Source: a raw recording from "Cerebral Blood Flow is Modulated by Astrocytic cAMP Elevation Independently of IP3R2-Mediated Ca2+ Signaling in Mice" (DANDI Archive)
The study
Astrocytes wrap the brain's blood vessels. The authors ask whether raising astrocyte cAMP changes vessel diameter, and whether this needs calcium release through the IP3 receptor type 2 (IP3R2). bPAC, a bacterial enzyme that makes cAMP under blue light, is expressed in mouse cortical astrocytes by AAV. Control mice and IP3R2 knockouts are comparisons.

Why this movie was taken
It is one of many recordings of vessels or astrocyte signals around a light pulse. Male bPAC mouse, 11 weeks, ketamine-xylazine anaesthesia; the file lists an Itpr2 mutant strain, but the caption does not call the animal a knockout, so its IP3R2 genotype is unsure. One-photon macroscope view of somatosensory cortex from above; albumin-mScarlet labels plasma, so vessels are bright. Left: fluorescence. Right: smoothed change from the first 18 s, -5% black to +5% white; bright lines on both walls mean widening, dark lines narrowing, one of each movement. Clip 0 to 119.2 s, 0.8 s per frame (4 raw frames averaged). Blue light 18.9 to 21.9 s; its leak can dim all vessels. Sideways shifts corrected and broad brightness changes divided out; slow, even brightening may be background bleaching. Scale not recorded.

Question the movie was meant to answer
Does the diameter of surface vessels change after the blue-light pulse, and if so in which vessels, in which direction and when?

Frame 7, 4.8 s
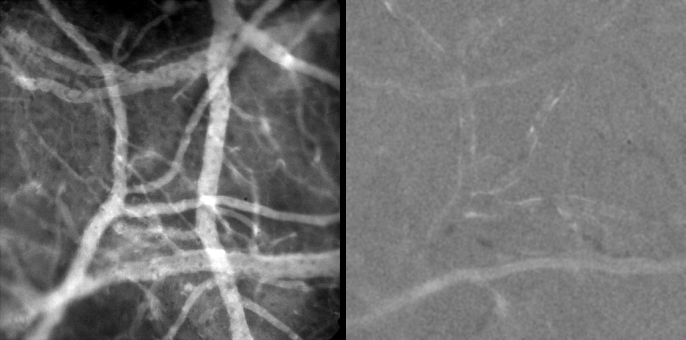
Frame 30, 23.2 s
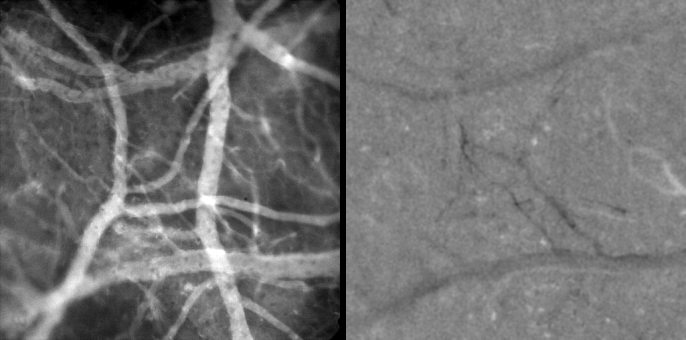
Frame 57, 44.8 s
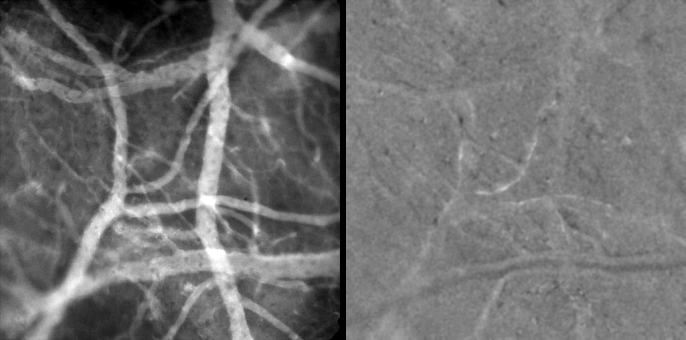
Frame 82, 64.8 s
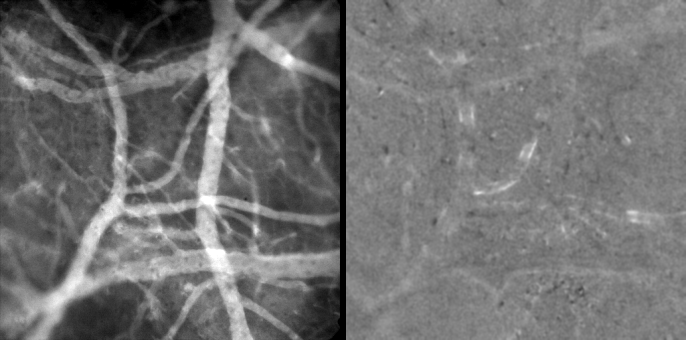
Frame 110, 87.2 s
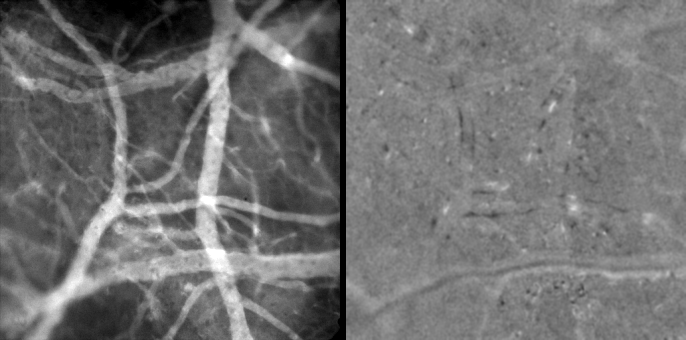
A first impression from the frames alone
The same short segments light up first: possible initiation sites for arteriolar relaxation. Seen: at 30.4 s widening is not uniform; compact bright pairs on both walls stand out at the trunk crossing, at a distal transverse site and on the upper oblique branch, while the intervening wall is faint. At 33.6-36.8 s the lines become continuous. The distal site is again a compact bright pair at 50.4 s, before the 54.4 s peak, and at 64.0-64.8 s, at the start of the third widening. Paired lines on both walls argue against displacement. Inference: some segments may have lower tone, denser endfoot or bPAC coverage, a side-branch junction, or pacemaker-like muscle, with relaxation then conducted along the wall. The earlier notes treat this only as local variation.

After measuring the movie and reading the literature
Short arteriole patches widen early, or alone
In one mouse recording, short stretches of small surface brain arteries suddenly widened, in the clearest case by about 12-15%; one stretch did this ahead of its neighbours in three of three widenings, but most leading spots changed each time and the widening did not visibly spread from that stretch.

First, what could not be tested. No expression map, muscle calcium, voltage, scale or faster frames exist here, so cause and mechanism are open. The source paper was not reachable.

The arteriole walls in this movie do not widen evenly. In the raw fluorescence, one short stretch of the transverse branch goes from 3% to about 15% wider within two frames near 30 s, both walls moving outward, while the adjacent wall stays within about 2% of baseline. The same stretch jumps again near 48 s and 63 s, so it leads its immediate flanks in three of three events. Normalising each position to its own peak keeps it ahead of the whole branch in two of three; in the first event, parts farther away reach half-peak earlier. The early profile of that branch repeats (r 0.50-0.75, shift p 0.02 or less).

The first reader's wider claim fails: only one of three named sites repeats. The trunk-crossing site leads once, mostly on one wall and beside a crossing vessel. The upper oblique site leads once and is then replaced by others; early profiles there and on the left trunk do not repeat.

Spread from the site is not seen. In the second event, once it has fired, the rest of the branch follows about 3 s later, nearly together at all distances (51.2-52.1 s). One pop at about 85 s stands alone, both walls bright in a branch otherwise narrowed. Against independence, 10 of 18 hits in this movie precede a branch rise above 2%, several within the same three dilations. In other6 0 of 5 did, and in other2 2 of 16, though other2 hits include noise (18 widening v 11 narrowing). A conducted wave faster than 0.8 s stays possible.

By eye, patches ahead of general widening recur in 2 of 3 other bPAC vessel movies, one from the same mouse and one from another. In the third, vessels that show patches in other6 dilated almost uniformly. The control's hits were near noise (5 v 4). Light dependence is unsettled: this movie has no hits before light where about 2.9 were expected, but other bPAC movies have three, and later rates do not consistently exceed the control.

My reading, at about 50%, is that short segments relax abruptly and partly independently while a slower shared drive sets when many go together. Smooth muscle as the unit is inference. The nearest paper opened shows imposed focal constriction of pial arterioles with little spread (PMC9481242). What remains new is unaimed focal widening with one repeating site; uniform calcium signals in ear arterioles (PMC4188025) speak against it. Averaging or correction would not create such a local two-wall step, but vessel overlap can, at crossings.

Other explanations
1. Initiation sites that conduct relaxation along the wall: about 15%. For: distal site leads its flanks in 3 of 3; 10 of 18 hits precede a branch rise. Against: no distance-delay gradient at 0.8 s, far parts earlier in event 1, changing leaders on the oblique branch, an isolated pop. A wave crossing the branch within 0.8 s cannot be excluded.
2. Local bPAC/cAMP or endfoot hot spots: about 15%. For: first cluster 8-11 s after light onset; main has 0 hits before light v about 2.9 expected from its later rate (rates; Poisson chance about 0.055, by inference). Against, weakly: 3 pre-light hits over 4 bPAC movies (other4 1, other2 2), some possibly noise; mild beaded widening at 4-8 s in main; pops 60-80 s after light. In one other animal the cAMP sensor signal was broad (fine SD 0.4% v coarse 5.4%), from a smoothed panel with unresolved cells. No expression map, so untested.
3. Fixed wall differences or side-branch junctions: about 15%. For: peak profiles often repeat. Against: leaders change; no clear branch seen at the distal site (by eye).
4. Optical or processing artefact: about 5% for the distal site. Vessel crossings do make false hits (trunk 190, other6 upL 50) and were excluded in a check. A fixed threshold would also read local lumen brightening as widening; a per-frame threshold was not run, but the change image shows two wall lines with a darker centre there.

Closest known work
Nearest opened: PMC9481242 (passages). Two-photon activation of arteriolar muscle gives focal pial constriction with minimal spread. Same: tone can change in a short stretch without spreading. Left as new: abrupt focal widening, not aimed at that spot, with one site repeating over three dilations.
PMC10487464 (opened, passages): albumin-mScarlet, macroscope, thinned skull, 3 s blue light; arterioles recognised by spontaneous diameter dynamics. Same method; the passages read do not map segments along a vessel. It also warns that blue light itself may dilate vessels.
PMC4188025 (opened, passages): ear arterioles show nearly uniform calcium oscillations with vasomotion, no asynchronous waves, and little vasomotion under anaesthesia; speaks against independent units, in another bed.
PMC10849963 (opened, passages): single axons dilate their target arterioles in cortex; a possible local input.
Not opened, abstracts only: PMC12337775 and PMC7481125 (conducted or retrograde dilation); PMC5019460 (localised intermittent dilation proposed in small retinal vessels); PMC10942987 (smooth-muscle calcium and cortical vasomotion).

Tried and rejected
Right-panel brightness as width: similar pattern but contaminated by vein crossings, so wall positions were used. Detector without exclusions: many crossing artefacts, then excluded. Rates per 100 px per min after light: main 2.40, other2 1.85, other6 0.47, other4 0.46, control 0.64; so no consistent excess over the control, and vessels and image quality differ. Frames 22-30 were excluded from the a check detector, so the pulse itself was not scored. Not run or not possible: bPAC overlay, faster frames, calcium or voltage, per-frame wall threshold, exact-site repeat in another recording of this field.
Data handling: 4 raw frames averaged to 0.8 s can blur onset and hide fast conduction but cannot create an abrupt local step; the broad brightness correction and shift correction act over large areas and would not make a 10-px two-wall event. The one-photon view sums depth, so overlapping vessels can fake events, chiefly at crossings.

